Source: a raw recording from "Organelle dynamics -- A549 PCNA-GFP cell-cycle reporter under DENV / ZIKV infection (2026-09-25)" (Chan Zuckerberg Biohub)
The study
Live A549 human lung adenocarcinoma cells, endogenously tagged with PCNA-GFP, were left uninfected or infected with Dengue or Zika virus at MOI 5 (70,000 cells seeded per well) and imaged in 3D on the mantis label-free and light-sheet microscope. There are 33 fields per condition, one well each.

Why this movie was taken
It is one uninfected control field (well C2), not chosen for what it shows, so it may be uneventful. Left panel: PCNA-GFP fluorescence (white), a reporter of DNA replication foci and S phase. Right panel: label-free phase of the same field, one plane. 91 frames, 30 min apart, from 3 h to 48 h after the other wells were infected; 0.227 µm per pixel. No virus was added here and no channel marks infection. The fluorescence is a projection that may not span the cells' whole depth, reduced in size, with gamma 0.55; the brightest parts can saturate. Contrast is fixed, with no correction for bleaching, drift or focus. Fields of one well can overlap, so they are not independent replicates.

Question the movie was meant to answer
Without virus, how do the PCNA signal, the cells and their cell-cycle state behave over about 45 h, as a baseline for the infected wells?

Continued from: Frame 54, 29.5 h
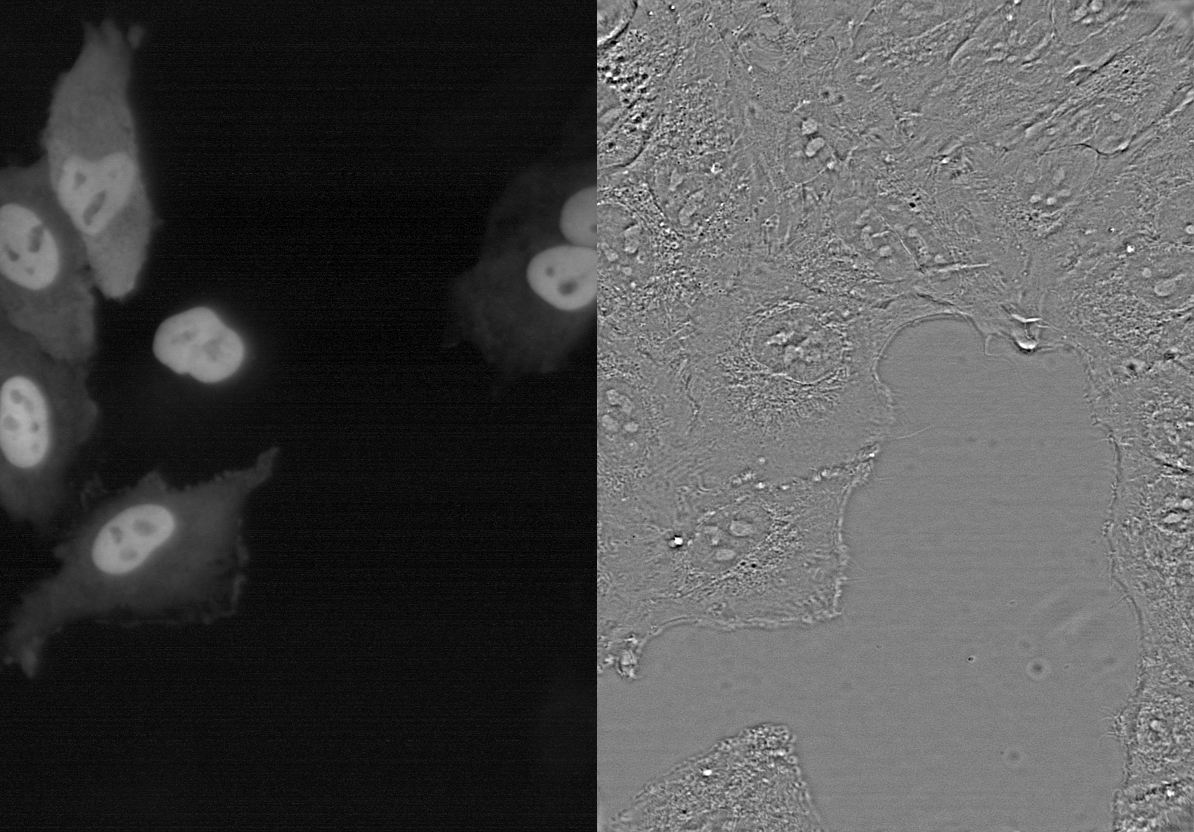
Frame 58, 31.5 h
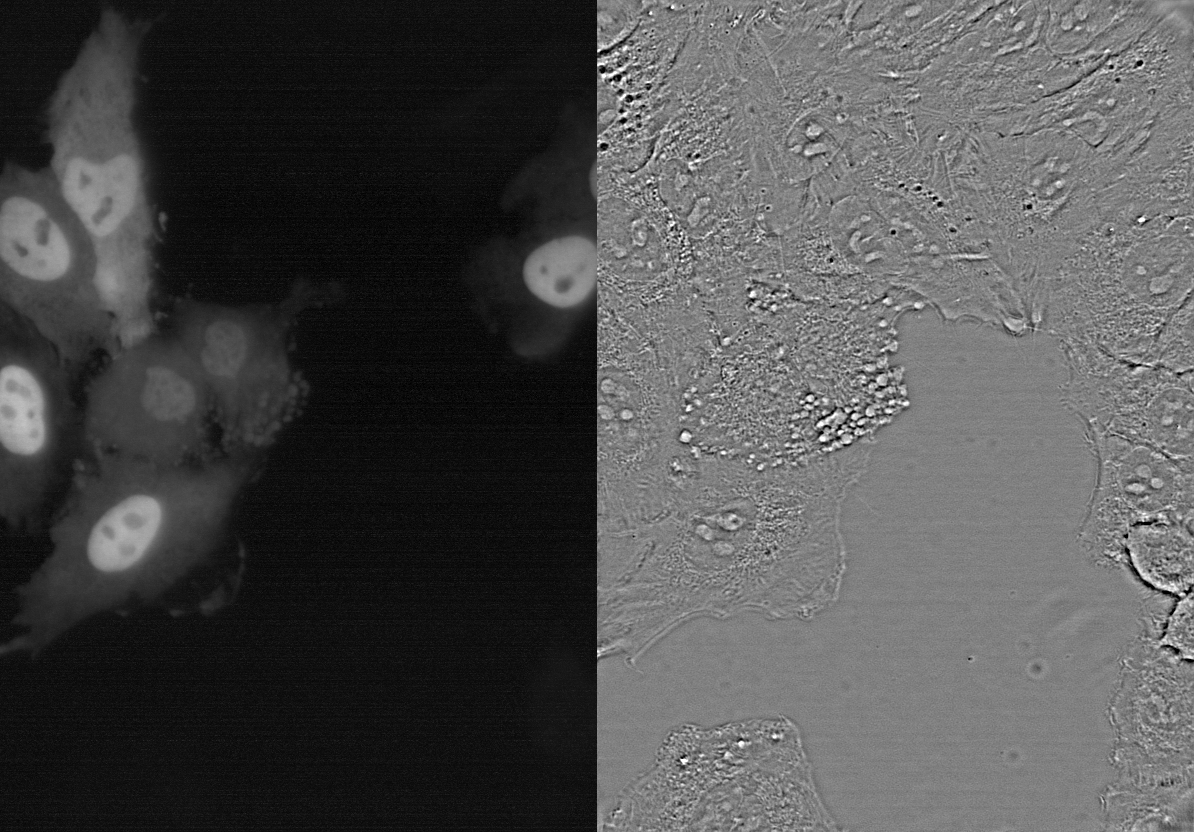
The colony-edge cell has completed G2 and mitosis, producing two daughters. Its nucleoli fade by 30.0 h and are gone at 30.5 h, while PCNA stays strictly nuclear, so this is probably prophase with the envelope still closed. By 31.0 h the cell has rounded on retraction fibres and its PCNA has spread throughout; faint dark bands probably mark condensed chromosomes, either at metaphase or already separating. At 31.5 h two flattening daughters with blebbed edges are beginning to re-import PCNA into small nuclei. They look dim because a formerly nuclear pool now fills both cell bodies. It entered mitosis about 3 h after S phase, like the first cell, and about 17 h after S onset.

As it rounds, an older daughter extends into the vacated space, then shortens as the new pair respreads. Both earlier pairs stay focus-free.

Across the gap, a barely labelled cell rounds at 31.0 h and two rounded cells are there at 31.5 h, probably another division. The two abutting tagged cells at the opposite margin draw apart, so a boundary shows again between their bodies.

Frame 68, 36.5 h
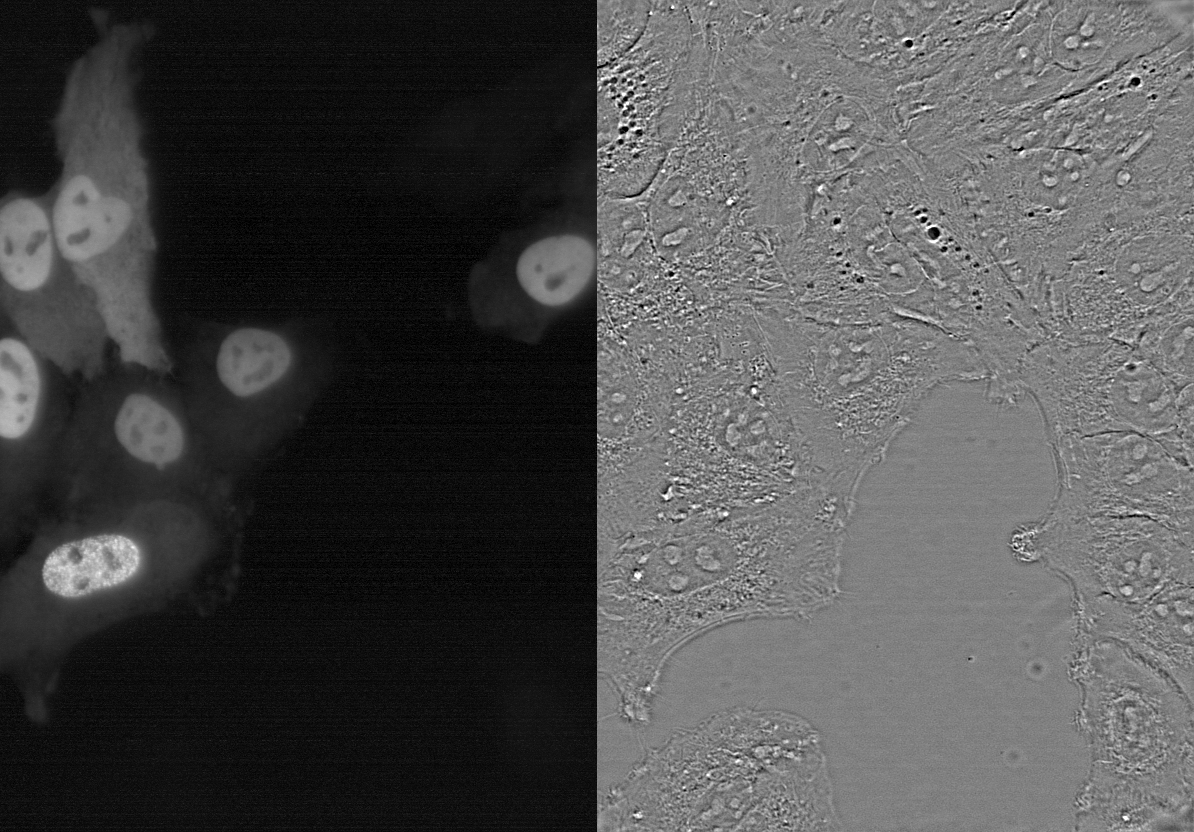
One daughter of the first replicating cell, the one at the free edge, has started a second S phase, while its neighbouring sister remains focus-free. Its PCNA is even at 32.0 h and in bright, patchy foci by 32.5 h, then forms denser, finer foci filling the nucleus by 36.5 h, repeating the two earlier onsets as clamps probably load at more domains. Its G1 lasted only about 9 h, whereas the older pair has stayed focus-free for about 28.5 h. Sisters therefore need not stay synchronous; in other human cells, DNA damage from the mother's S phase raises p21 and can hold daughters in G1 (PMC5364389), and that, differences in CDK activity, or open space at the edge might explain this.

The newest daughters lose their blebs and spread by 32.5 h. Their nuclei enlarge and brighten as PCNA is re-imported, nucleoli re-emerge and the cytoplasm dims, fitting early G1.

Across the gap, the rounded pair has flattened by 32.5 h, strengthening the division reading. One of the two tagged cells at the opposite margin moves its nucleus out of view; the other stays, still focus-free.

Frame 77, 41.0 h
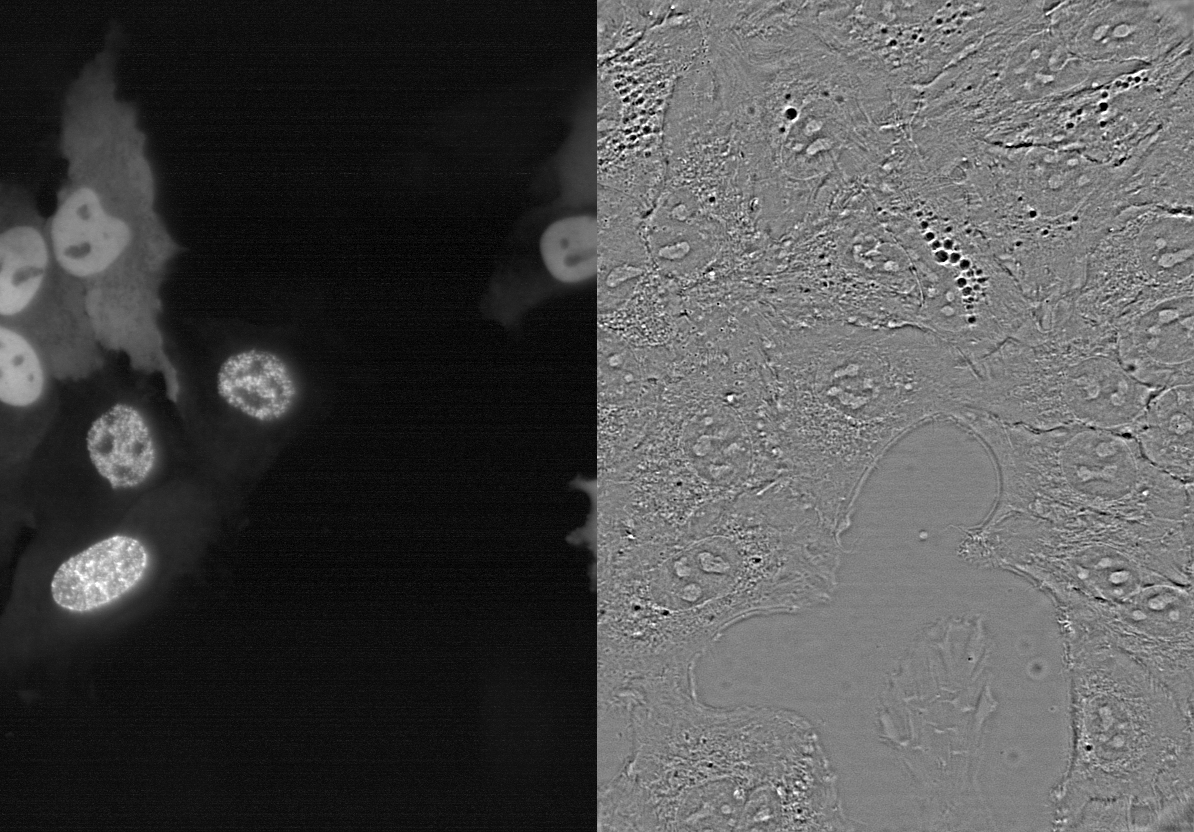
The newest daughters, born at about 31 h, have both entered S phase, a short time apart. The one nearer the replicating cell shows a few faint spots in otherwise even PCNA at 38.5 h and bright, sparse foci by 39.0 h; the foci are denser by 41.0 h. Its sister, nearer the free edge, stays even until 40.0 h and is full of foci by 40.5 h. At each onset total nuclear PCNA rises by about a fifth to a quarter while the level between foci falls only 10 to 20%, so clamp loading probably draws on newly imported PCNA as well as the free pool. Their G1 phases lasted about 7.5 and 9.5 h, so these sisters stayed much closer in timing than the previous pair.

The earlier replicating cell, about 9 h after onset, is probably in mid-S. Its sister remains focus-free about 17.5 h after division, as does the oldest pair at about 33 h. That pair keeps nuclear PCNA only about 2 to 3.5 times its cytoplasmic level, but the other focus-free sister is as strongly nuclear as cells about to replicate, so partitioning alone does not mark arrest.

The gap shrinks by about a third from 37.0 h. From 40.0 h a barely labelled cell pushes a thin, ruffled lamella some 50 µm into it from below.

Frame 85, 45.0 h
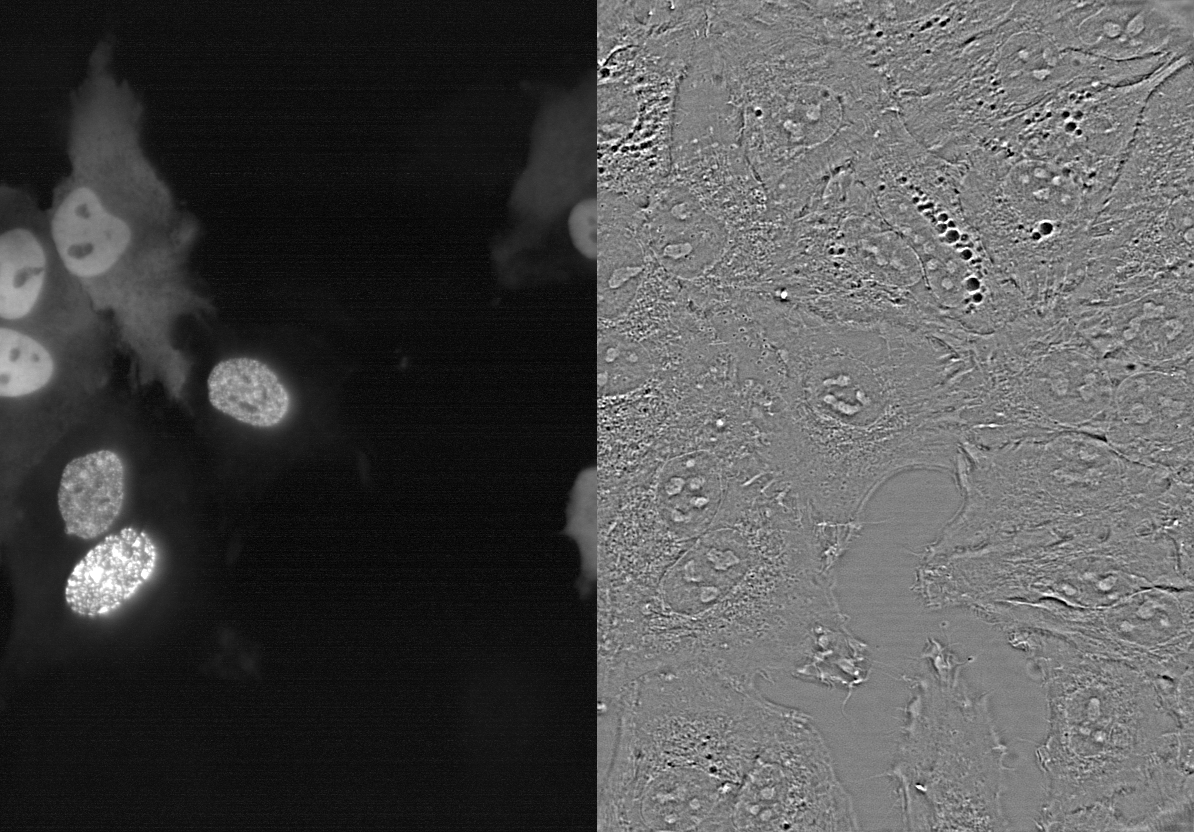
The three replicating cells move further through S phase, and no tagged cell divides or newly enters it. The earliest, about 13 h after onset, is probably passing into late S. Its fine foci and rim signal persist to 43.5 h, then gather into larger, brighter clusters at the rim and inside by 45.0 h, as clamps concentrate on late-firing heterochromatic domains. The timing matches the two completed S phases of about 14 and 15.5 h. The two younger sisters still look early to mid-S: their sparse foci become finer and more even, filling nucleoplasm that was dark at 41.0 h, probably as more origins fire.

The gap narrows as cells advance from several sides. A thick ruffle grows into its lower bay from 43.5 h and carries faint GFP, so it is probably the leading edge of the late-S cell or a tagged neighbour; replication does not stop cells here from migrating.

The non-replicating sister stays focus-free about 21.5 h after division, and the oldest pair about 37 h, strengthening the case for quiescence.

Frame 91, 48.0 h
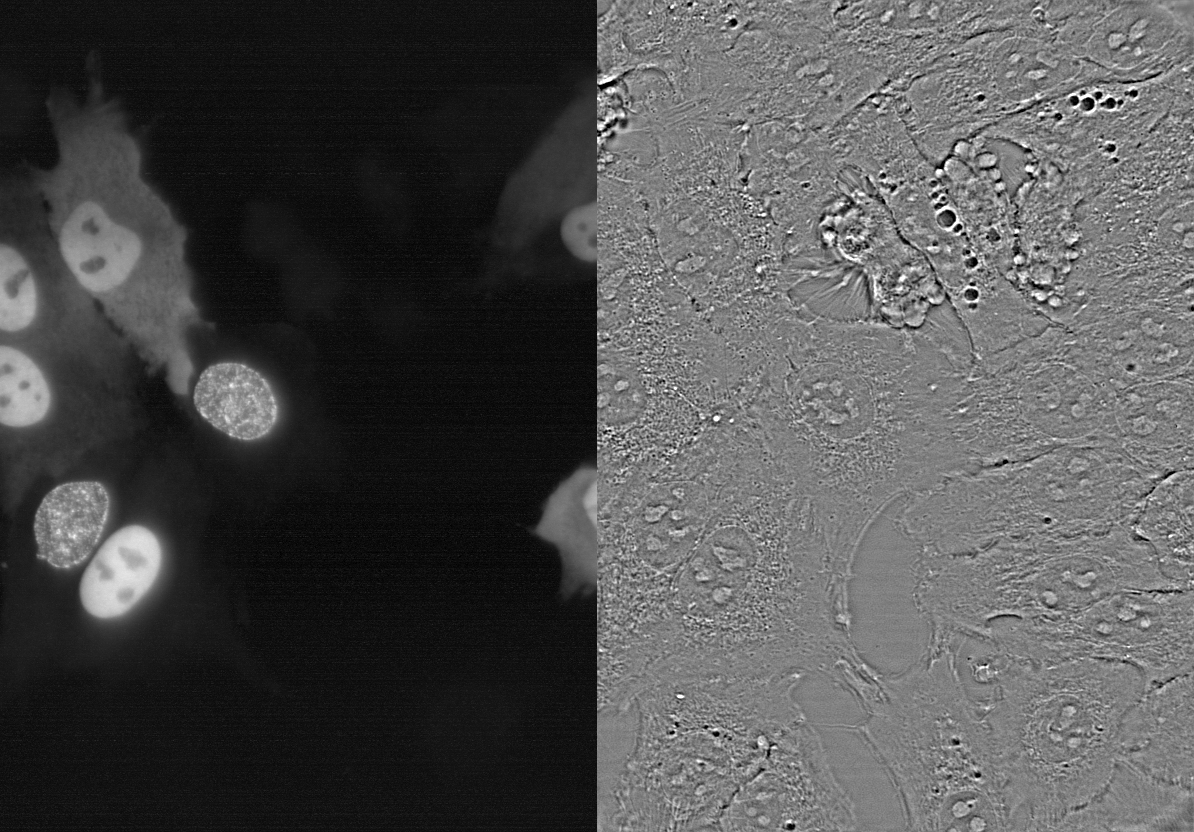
The earliest replicating cell has finished S phase and entered G2. Its foci merge into fewer, larger clusters by 46.5 h; at 47.0 h only a few small foci remain in otherwise even PCNA with clear nucleoli, and by 47.5 h they are gone, as clamps unload after the last domains are copied. Its S phase lasted about 14.5 to 15 h, between the two earlier cells; at 48.0 h its nucleus is still intact, so its division falls outside the movie. The younger sisters, about 7.5 and 9 h after onset, sharpen foci at the rim and inside, probably nearing mid-S.

Two barely labelled cells round up by 47.5 h, with faint diffuse signal, and each becomes a blebbing pair by 48.0 h. Pairing and retraction fibres favour cytokinesis over apoptosis. A third rounds from 46.0 to 46.5 h and has flattened, with blebs, by 47.0 h, probably after dividing.

Advancing cells meet across the gap, splitting it into small remnants. The oldest pair is still focus-free after about 40 h, so this uninfected baseline mixes steady cyclers with long-arrested cells.

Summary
These uninfected A549 cells use PCNA as a sliding clamp for DNA synthesis. It is even in nuclei during G1 and G2, forms foci on replicating DNA, and spreads through the cell when the nuclear envelope breaks down in mitosis. One G2 cell divided by 8.0 h, and its daughters stayed focus-free for about 40 h. A cell at the opposite margin, already replicating at the start, finished S phase near 10.0 h and went through mitosis at 12.0 to 13.5 h. Another cell began S phase at about 4.5 h, finished near 20.0 h and divided by 23.5 h. A fourth, focus-free at first, replicated from about 14.0 to 28.0 h and divided by 31.5 h. The daughters of these last two then diverged. One replicated from about 32.5 to 47.0 h while its sister stayed focus-free to the end; the younger pair entered S phase at about 38.5 to 39.0 and 40.5 h. Foci began sparse, became fine and dense, then gathered into larger clusters, probably tracking early to late origin firing. Cells meanwhile divided and migrated, reducing the open substrate by about 95% and splitting the gap by 48.0 h.

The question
Partly. The tagged cells give a coherent baseline: S phase of about 14 to 15.5 h (three complete), S-phase end to mitosis about 2 to 3 h (three cells), and G1 of about 7.5 to 9.5 h in three daughters, alongside three daughters that never replicated in view. A tagged cell at the opposite margin also stayed focus-free from about 23 h to the end. Frames at 4.5, 20.0 and 23.0 to 23.5 h show one S phase and division; 14.0, 28.0 and 31.0 to 31.5 h show another; 32.5 and 47.0 to 47.5 h bound a third. S phase is about twice the 7.2 h reported in HeLa cells with a PCNA chromobody (PMC3447815); cell line, tag or imaging light could contribute. No tracked tagged cell visibly died. The sample is a few cells in one field, many neighbours are almost unlabelled, cells leave view, and fine foci could be missed. It cannot give population fractions or any viral effect.

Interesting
First, sisters took different paths: one began S phase about 9 h after division, while the other was still focus-free about 24.5 h after it. Spontaneous damage in the mother's S phase can raise p21 and arrest daughters (PMC5364389), and A549 cells with tagged PCNA lose much of a prolonged quiescent-like state without p21 (PMC11876327); crowding is another possibility. The divergence is clear; the cause here is a guess. A CDK2 activity sensor and p21 staining after tracking would test it.

Second, the oldest, non-replicating pair kept nuclear PCNA only about 2 to 3.5 times its cytoplasmic level, below most cells about to replicate. Yet the later non-replicating sister was as strongly nuclear as those cells, so partitioning does not reliably report commitment. In late S the nucleoplasm between foci dimmed to roughly 60% of its G2 level, then refilled, so replication sites hold a substantial share of the pool. Blur, cell thickness and saturation limit these values. Calibrated 3D ratios and FRAP would test both.

Third, many cells with almost no GFP divided too, often showing faint diffuse signal when rounded. They may lack the full tag or silence it, so the visible cells may be a biased sample. Weak labelling is clear; its cause is not. Genotyping sorted cells and total PCNA staining would distinguish these.

